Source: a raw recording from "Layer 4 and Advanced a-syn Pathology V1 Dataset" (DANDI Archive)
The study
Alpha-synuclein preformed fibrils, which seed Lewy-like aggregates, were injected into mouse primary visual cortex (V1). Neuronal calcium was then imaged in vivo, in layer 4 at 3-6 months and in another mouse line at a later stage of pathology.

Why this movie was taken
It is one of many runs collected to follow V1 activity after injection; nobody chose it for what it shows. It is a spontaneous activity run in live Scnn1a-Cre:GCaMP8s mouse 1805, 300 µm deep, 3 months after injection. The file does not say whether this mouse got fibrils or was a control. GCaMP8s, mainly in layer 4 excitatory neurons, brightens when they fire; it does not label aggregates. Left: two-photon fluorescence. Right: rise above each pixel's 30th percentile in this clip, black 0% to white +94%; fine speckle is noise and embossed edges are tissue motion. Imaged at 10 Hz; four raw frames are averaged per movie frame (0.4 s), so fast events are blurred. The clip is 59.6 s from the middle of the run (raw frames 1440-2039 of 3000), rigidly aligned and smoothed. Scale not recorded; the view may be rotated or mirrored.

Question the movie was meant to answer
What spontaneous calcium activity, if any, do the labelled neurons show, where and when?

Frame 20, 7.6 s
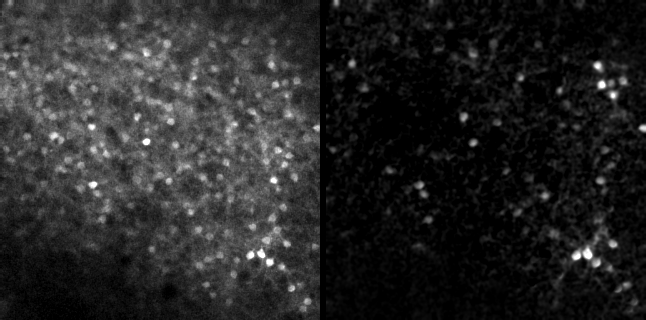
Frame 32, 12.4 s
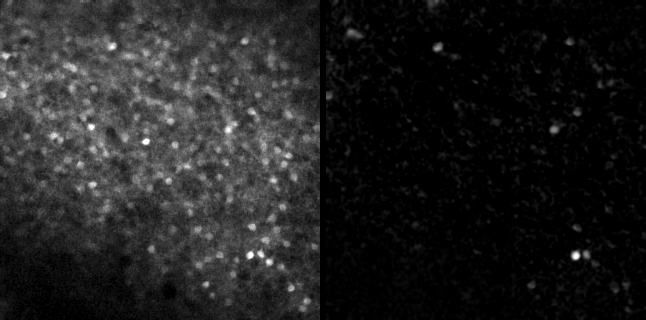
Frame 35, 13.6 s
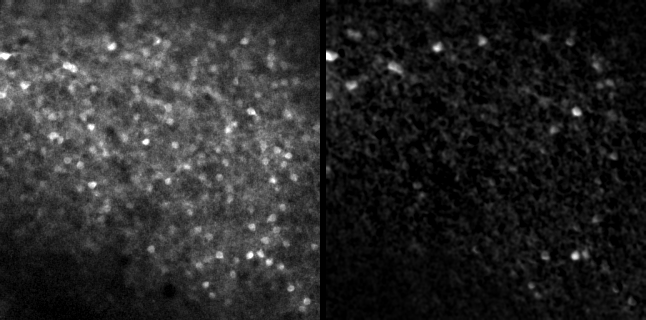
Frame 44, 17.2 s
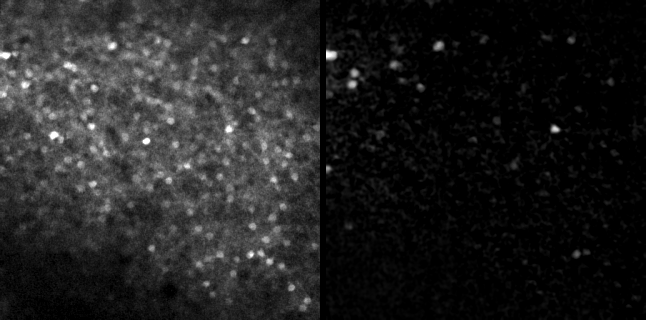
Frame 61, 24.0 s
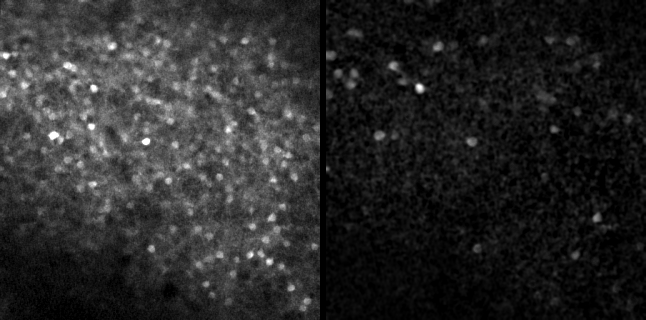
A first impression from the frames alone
Nearly the same five-cell constellation reappears about 49 s later. Frames: the sparse maps at 3.2 s and 52.0 s share at least five raised somata at matching positions, although different cells dominate most of the time between them. Not all members return: a bright field-edge cell at 3.2 s is missing at 52.0 s. The notes report that the opening ensemble returns, but not this cell-by-cell match. In other cortical work, spontaneous ensembles recur. Inference: this may be reuse of a stored or input-defined ensemble. A return to the same focal plane would look similar.

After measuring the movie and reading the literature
Same scattered neurons flare twice, refocus partly involved
Five scattered neurons in a mouse's visual cortex brightened together early in a one-minute recording and once more, more weakly, about 49 seconds later, but the tissue image had also partly returned to its earlier appearance, and a single return cannot show that a stored activity pattern was replayed.

In this one-minute clip of spontaneous activity in mouse V1, five scattered neurons are strongly on together at about 2.4-6 s. All five are on together once more, at about 51.2-51.6 s. The reader's match is real, with limits. Only 7 of the 15 cells clearly active at frame 9 return, and 23 of the 30 cells active in the second window are new. The return is weaker (26-61% of the first level at frame 131), and at that frame only four of five pass a 25% cut.

What cannot be tested comes first. No running, arousal or structural record exists, and only 60 s of the 300 s run was available. So neither a stored ensemble nor an outside drive can be shown; the cause is unknown.

Is the overlap chance? Surrogates matched for rate and number of active cells, corrected for searching later frames, give p<=0.0043. Simpler shuffles are weaker (p=0.01-0.17 at K=6), and over all 438 regions the epochs are barely alike (r=0.06, p=0.10). It is a subset, not the whole pattern.

Is it the same focal plane returning? In part, perhaps. Quiet tissue drifts from its early look and partly returns at frames 127-146 in all four quadrants. Map similarity to frame 9 is as high at frame 138, without the five together, as at frame 131. One of the five cells is explained entirely by this slow change. Yet two cells went from near zero to about 90% in about 2 s at nearly constant texture, four of five later switched off while it stayed put, and fifteen earlier frames with the same texture never had more than two on. Regressing texture out leaves the peak at frame 130 (p=0.018 to <0.001), though within the returned window alone the five-cell test is p=0.054. That texture means depth is my inference; weak neuropil activity could mimic it.

Could processing make it? The clip is one optical section, not a projection. Averaging four frames merges events within 0.4 s, so it can inflate synchrony and hide order, but it cannot link frames 49 s apart. The percentile baseline, smoothing and damping change amplitudes and which cells pass threshold. The excerpt hides whether this recurs, and the pair was picked by eye.

Similar recurrence appeared in 1 of 4 other movies and not in this mouse's other clip, which is a different field. The record does not describe it and no source paper was found. Recurring spontaneous ensembles are established in layer 2/3 visual cortex (PMC8376248); what remains is one possible layer 4 instance. Nothing ties it to fibrils.

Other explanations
1) Return to the same focal plane alone, about 15%. For: quiet texture returns in 4 of 4 quadrants; texture similarity tracks population similarity in 5 of 5 movies, r=0.19-0.57; one of the five cells is explained by the slow variable. Against: on/off changes at near-constant texture, 15 matched-score earlier frames without the event, coactivity surviving regression. A nonlinear or local axial shift could escape these tests.
2) Chance overlap in a picked frame pair, about 15%. For: two cells are often on (129,227 in 52% and 142,147 in 25% of f31-150); whole population p=0.10; K=6 shuffle p up to 0.17; one return, found by eye. Against: search-corrected p<=0.0043. The surrogates treat cells as independent, so any shared fluctuation counts as signal.
3) Common drive (arousal, movement, light) rather than a stored ensemble: a form of the best explanation; untestable here.
4) Processing artefact, under 5%: see full report. Residual shift <=0.55 px, no duplicate frames, 0.1% saturation; the central soma is clipped in the left panel.
5) Fibril pathology, about 3%: injection status unknown.

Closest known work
Nearest: PMC8376248 (opened; Perez-Ortega et al. 2021): spontaneous and evoked ensembles in awake mouse visual cortex, detected against circular-shift surrogates, many preserved up to 46 days. Same: subsets of excitatory cells recur without visual stimulation, core members return while others change. Differs: layer 2/3, GCaMP6, three planes 5 um apart merged, many recurrences. Left as new: only a possible layer 4 instance seen once in one mouse.
PMC7318612 (opened): axial motion of microns alters ROI intensity; somata relatively little, boutons much; marker-based correction. Same: the main confound. Differs: synapses, with a marker.
PMC8643497 (opened): striatal fibrils raise spontaneous activity and whisking-linked correlation in S1 layer 2/3, not stationary correlation. Differs: no recurrence test.
PMC4338011, PMC11015011: search openings only, not opened.

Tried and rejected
First traces were offset by 6 px and not used; corrected in a check (a check failed). Onset order: half-rise frames 6-7 early and 126-129 late, too coarse for a sequence claim. Vessel contrast as z-marker: flat and noisy, uninformative. Circular-shift recurrence scan counts general synchrony as recurrence (14-98% of templates); the uncorrected count-matched scan is superseded by the search-corrected one. Part E of a check crashed and was rerun as a check. The frame comb in the texture score was a train/test parity effect, averaged out.

